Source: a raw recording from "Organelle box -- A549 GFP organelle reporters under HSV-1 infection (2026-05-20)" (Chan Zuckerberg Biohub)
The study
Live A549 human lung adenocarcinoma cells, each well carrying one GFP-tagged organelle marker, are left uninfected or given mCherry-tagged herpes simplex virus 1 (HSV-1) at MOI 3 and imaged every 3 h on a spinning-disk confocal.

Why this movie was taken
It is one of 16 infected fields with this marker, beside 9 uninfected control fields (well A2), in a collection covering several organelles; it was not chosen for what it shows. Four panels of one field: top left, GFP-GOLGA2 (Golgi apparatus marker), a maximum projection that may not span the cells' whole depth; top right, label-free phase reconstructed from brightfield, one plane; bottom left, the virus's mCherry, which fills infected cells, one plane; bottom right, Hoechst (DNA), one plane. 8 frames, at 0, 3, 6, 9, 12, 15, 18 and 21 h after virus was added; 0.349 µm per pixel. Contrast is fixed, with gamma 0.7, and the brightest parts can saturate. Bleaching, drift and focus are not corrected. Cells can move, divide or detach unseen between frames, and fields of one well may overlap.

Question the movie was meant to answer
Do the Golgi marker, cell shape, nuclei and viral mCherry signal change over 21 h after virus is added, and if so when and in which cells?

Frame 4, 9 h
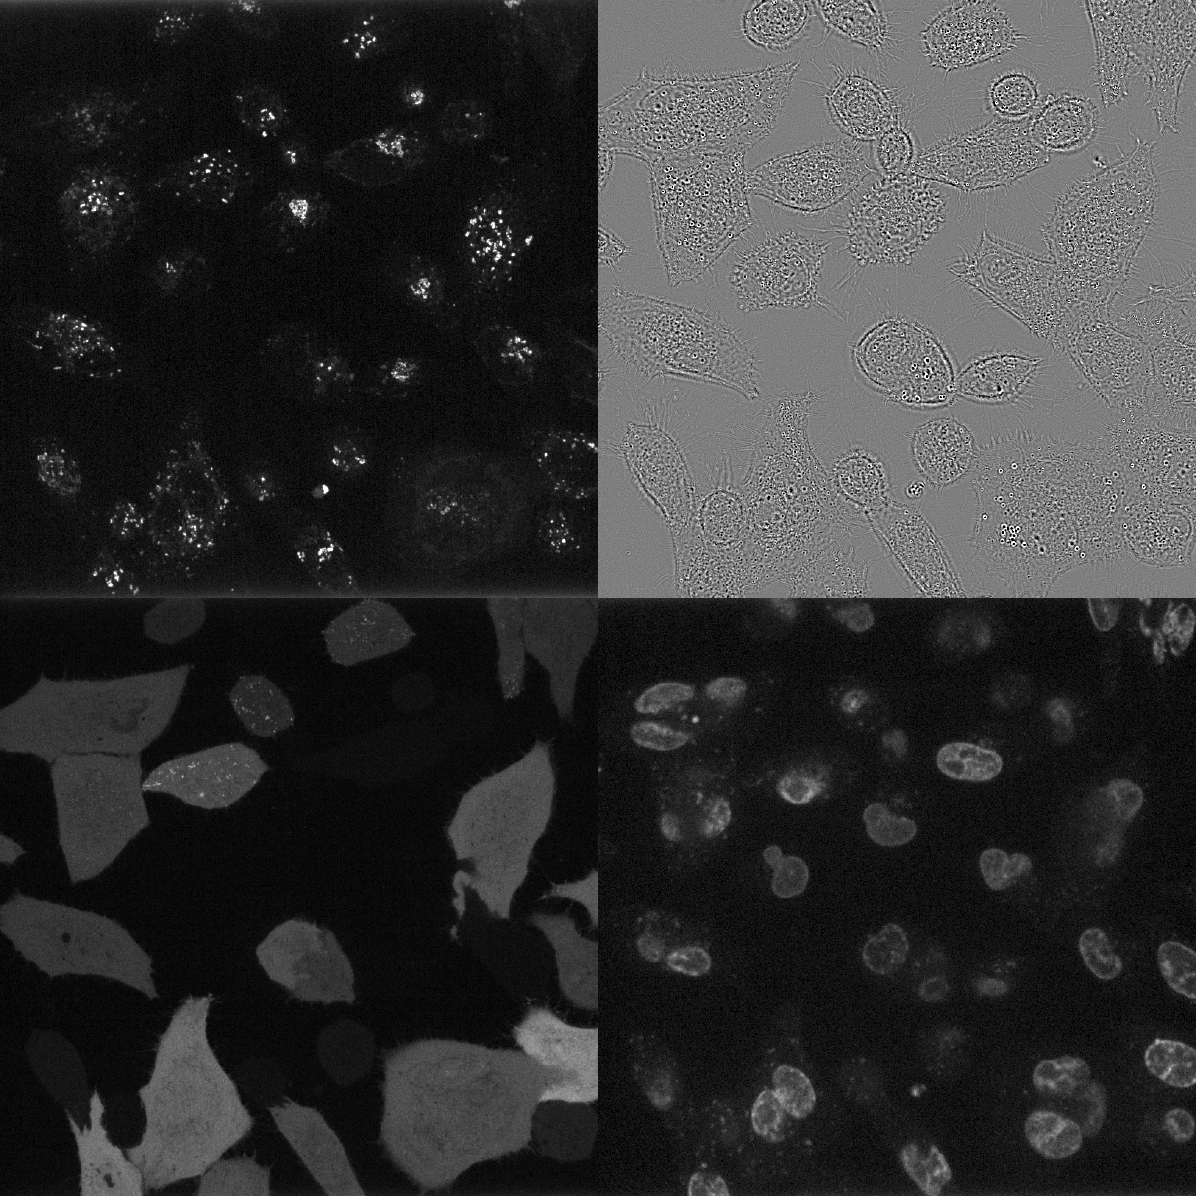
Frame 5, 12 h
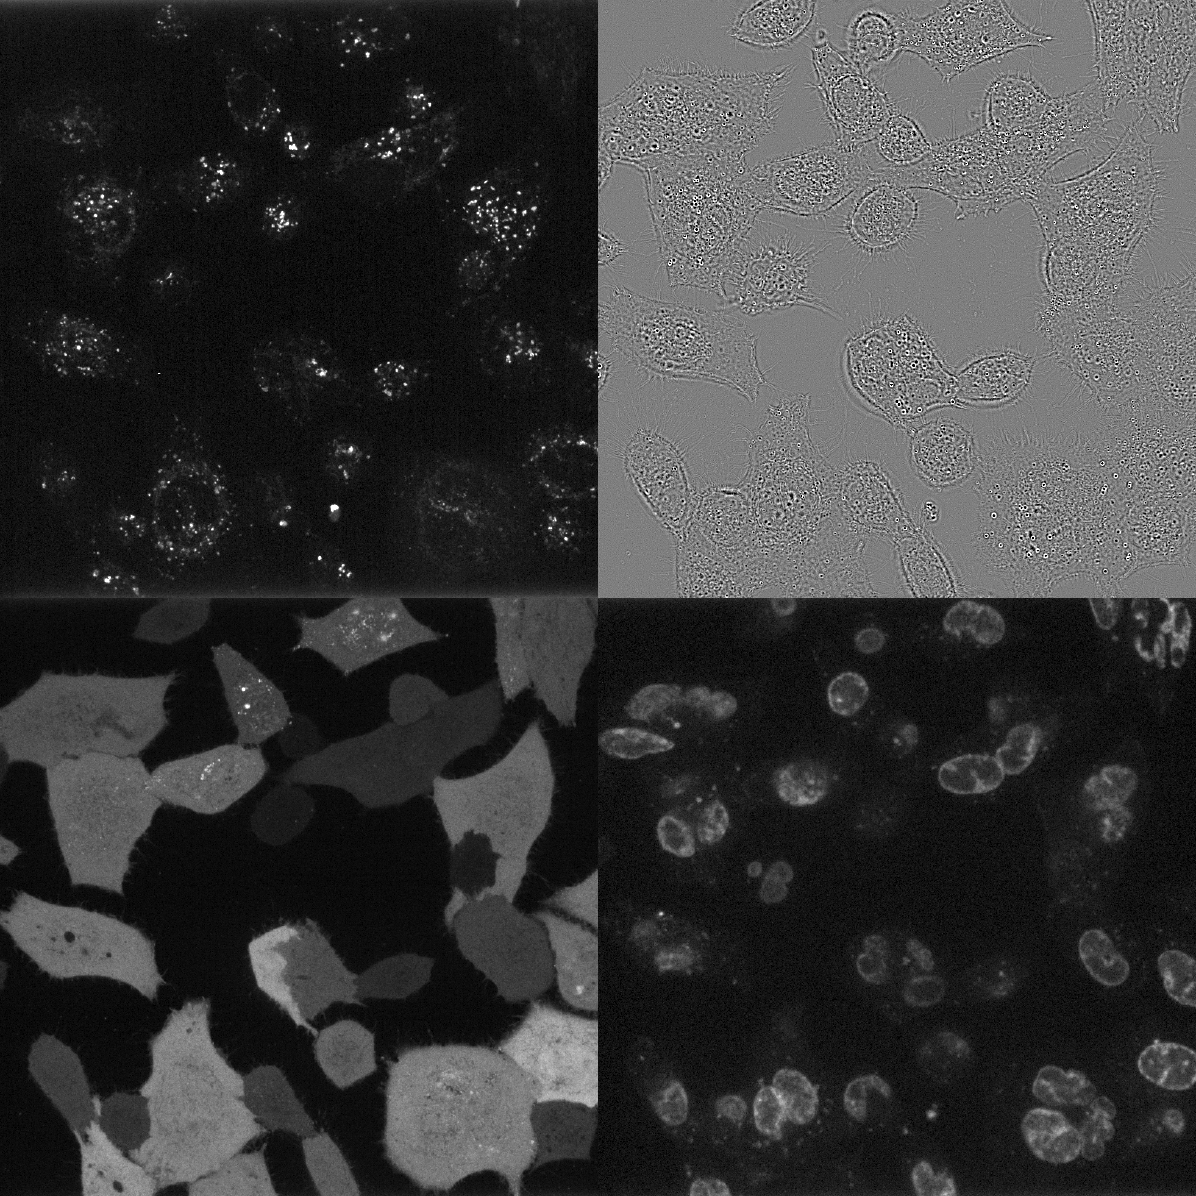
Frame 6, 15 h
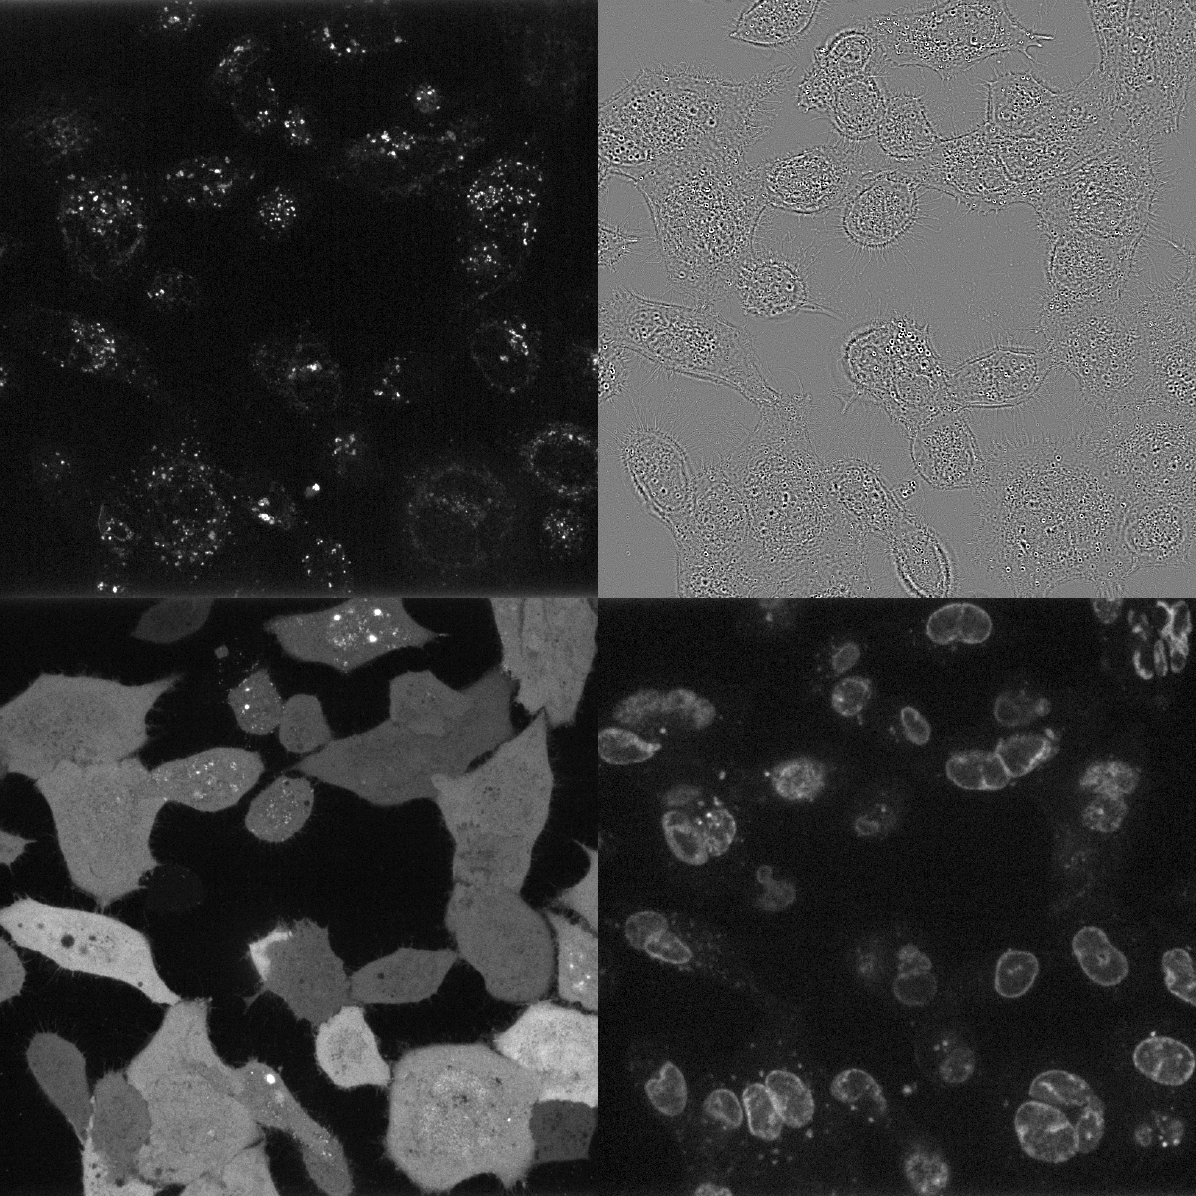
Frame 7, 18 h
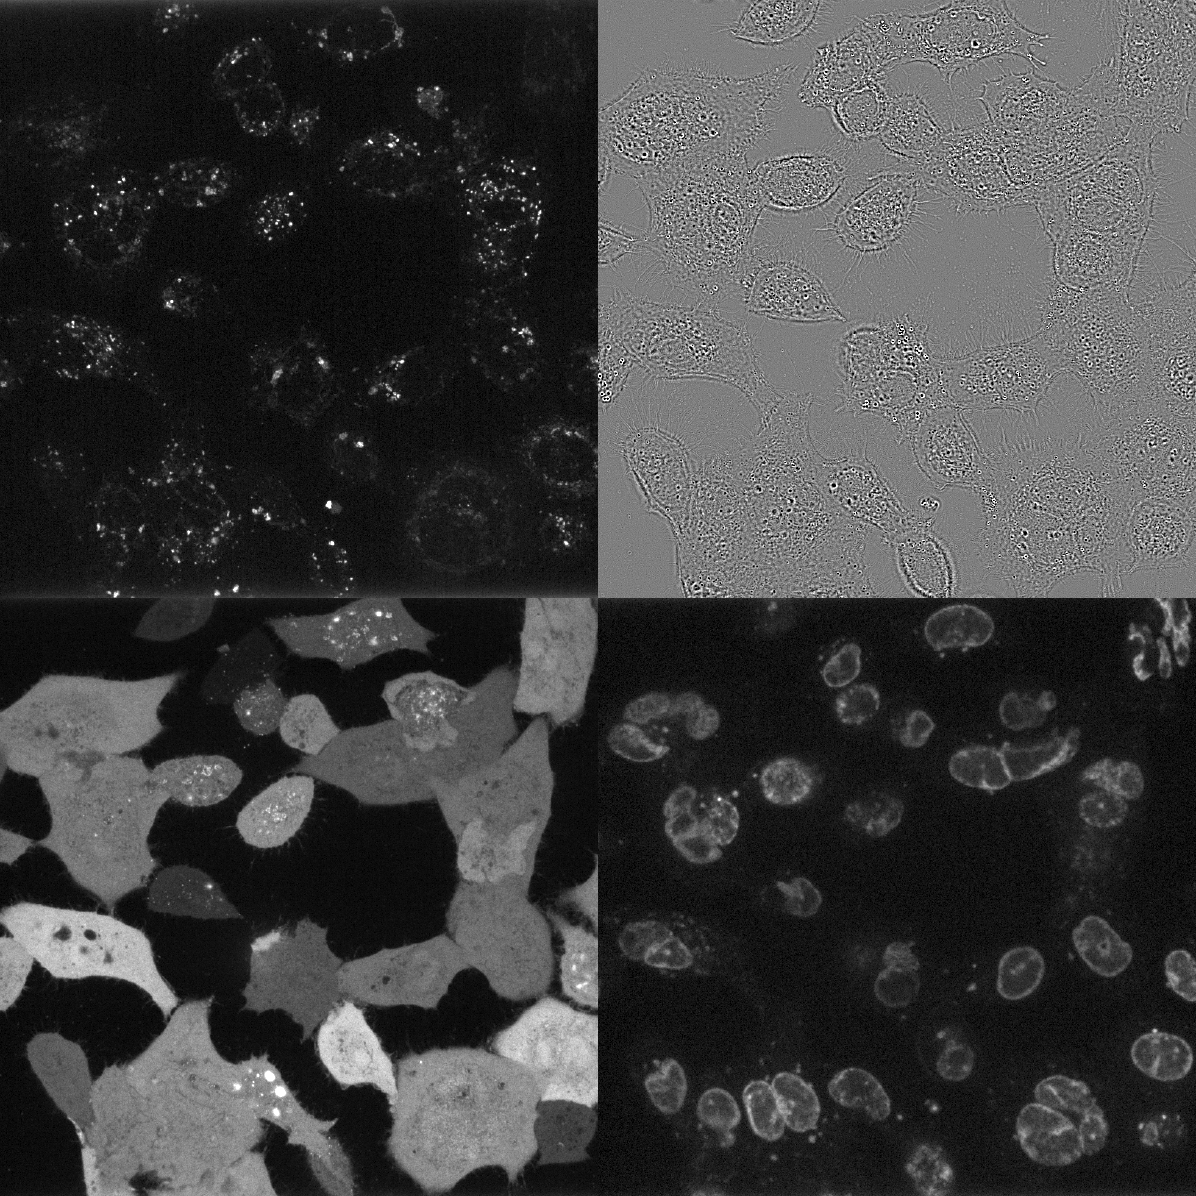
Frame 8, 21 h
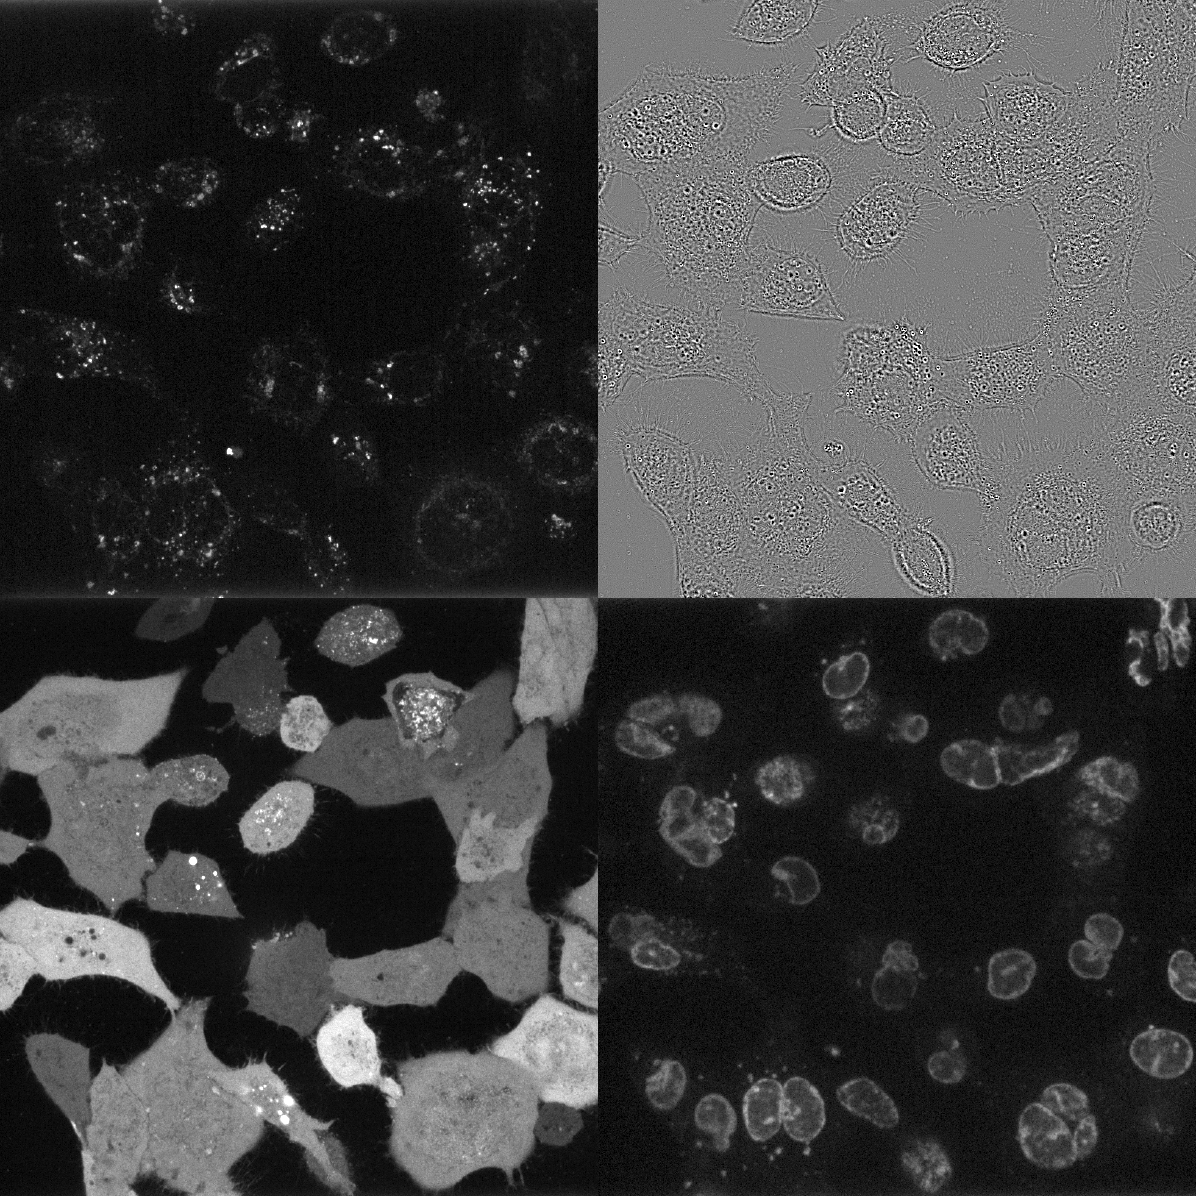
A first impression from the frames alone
Large mCherry bodies form at low reporter levels, while the brightest cells stay smooth. Seen: the teardrop cell has only a trace of mCherry at 15 h, puncta at 18 h and large round bodies at 21 h, while its diffuse signal stays among the lower ones. The bright left cell and the very bright lower-centre cell show no comparable bodies. Inference: overall reporter concentration or time since detectable expression does not by itself determine aggregation. Uptake of neighbour debris, lysosomal capture, autophagy or a different infection state could do so. mCherry resists lysosomal degradation (established), so some bodies may be taken-up material and not the cell's own expression.

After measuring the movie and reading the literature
Bright viral-reporter bodies sit mostly inside nuclei
In 30 of 41 herpes-infected cells carrying several bright red viral-reporter bodies at 21 h, the bodies fell in the nucleus more often than its area predicts, which argues against material eaten from neighbours, and dim cells were not more likely than bright ones to have them.

What could not be tested comes first: the archive does not name the mCherry construct, and there is no capsid or lysosome stain and no mCherry z-stack, so cause and mechanism are inferred. A check of alignment between the red and DNA images was uninformative.

The named cells do differ as described. The teardrop cell rises from background at 12 h to a moderate 66 units at 21 h, about 8th lowest of 30, yet carries round bodies up to 3.6 µm; the left and lower-centre cells, at 166 and 200, show no such bodies by eye in the imaged plane. Faint puncta are already present in the teardrop at 15 h.

The general claim does not hold. At 21 h, 13 of 57 dimmer territories carried three or more large bodies, but so did 17 of 30 in the brightest quarter, and only 6 of those 30 had none. Correlation of spot number with diffuse level changes sign with the threshold, from +0.42 to -0.28. The detector makes false calls in bright cells and also misses many planted bodies there (0-85% recovered). Diffuse level alone does not determine body content; nothing stronger is supported.

The first reader missed the location. Among cells with three or more bodies, the nuclear share exceeds the nuclear area share in 20 of 24 at 15 h and 30 of 41 at 21 h (117 of 192 bodies, 67 expected), across four infected fields of one well. In the teardrop 98% of body signal is nuclear. One B2_9 cell with almost no diffuse mCherry has puncta at 9 h that are 93-100% within the nucleus and densest in a Hoechst-poor hole. Uptake or lysosomes would be cytoplasmic, so they are a poor account of most large bodies. But 11 of 41 cells are not nuclear-enriched, one named cell is not at 12 h, and small spots are barely enriched, so cytoplasmic material, taken up or not, is also present.

The best inference is nuclear accumulation of the cell's own viral mCherry-bearing material. Nagel 2012 (PMC3432071) described large nuclear aggregates of fluorescent VP26 in a fraction of HSV-1-infected cells, and PMC4664988 reviews them. Whether these are the same is untested; free mCherry in nuclear condensates would look alike. The images are single slices, and the same processing gives no spots in the one uninfected field, so processing did not create the bodies, though a slice may miss some. What is left as possibly new is one extreme cell with bodies and almost no diffuse pool. This is a real but largely known kind of phenomenon.

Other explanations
1) Uptake of neighbour debris, lysosomes or autophagy (first reader): about 15% for large bodies, higher for cytoplasmic specks. For: teardrop touches an infected neighbour, debris trails are visible in B2_14, and 11 of 41 cells lack nuclear enrichment. Against: nuclear location. Not tested directly.
2) Free mCherry gathered in viral or host nuclear condensates: about 25%; looks the same here.
3) Cytoplasmic bodies above or below the nucleus: about 10%. mCherry is one confocal slice, not a projection, but optical thickness and registration are unmeasured. The cell is also thickest near the nucleus, which can raise apparent nuclear counts.
4) Detection bias: explains part of the 'bright cells smooth' half (recovery 0-85%) and some calls at edges of bright cells.
5) Bleed-through or hot pixels: under 2% (uninfected field clean).
6) Mixed virus genomes or infection stage deciding which cells form bodies: open, not testable here.

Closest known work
Nearest: PMC3432071 (opened), Nagel 2012. Fluorescent VP26 HSV-1 forms large nuclear aggregates of capsid proteins, often without capsids, in 25% of nuclei at 6 h and 70% at 10 h with a GFP tag (Vero, 10 PFU/cell); tendency varies with tag, cell type and time; smaller nuclear and cytoplasmic dots coexist. Same: large nuclear bodies in some cells, small dots elsewhere. Differs: known construct, fixed cells; here live A549, unknown construct, strong diffuse fill.
PMC4664988 (opened): review with PRV data; assemblons as dead-end capsid-protein aggregates linked to expression and dimerisation; the mCherry-VP26 fusion is among the less aggregating.
PMC7948757 (opened): MOI 3 time-lapse with eYFP-VP26/gM-mCherry, large variation in stage between cells; passages read do not treat large nuclear bodies.
PMC10374626, PMC6570482, PMC10901367: search only, cell-to-cell heterogeneity.
Left as new: per-cell comparison with diffuse level (no robust relation), and one cell with bodies and almost no diffuse pool.

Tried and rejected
Whole-cell watershed merged touching cells, so nucleus-based territories were used; these can mix neighbours. A check crashed and its detector flagged noise; only its picture was used. 'bg' values for main in checks fell on another cell and are ignored. 9 h body counts for B2_9 in a check merge puncta; checks replace them. A check pools repeated frames of the same cells, so the one-time-point counts of a check now carry the claim. The 0-outside result of a check was re-tested: 0-19 pixels outside depending on outline. Registration sweep: two fields peak within 2 px of zero shift but with very weak contrast, one is negative throughout and one hits the edge of the range; uninformative. Onset tracking of every cell was not done.
Could processing cause it? mCherry is a single slice, not projected or averaged; downsizing, gamma and fixed contrast change apparent size and saturate the largest bodies but cannot create them, as the same processing gives none in the uninfected field. A single slice can miss bodies in 'smooth' cells.

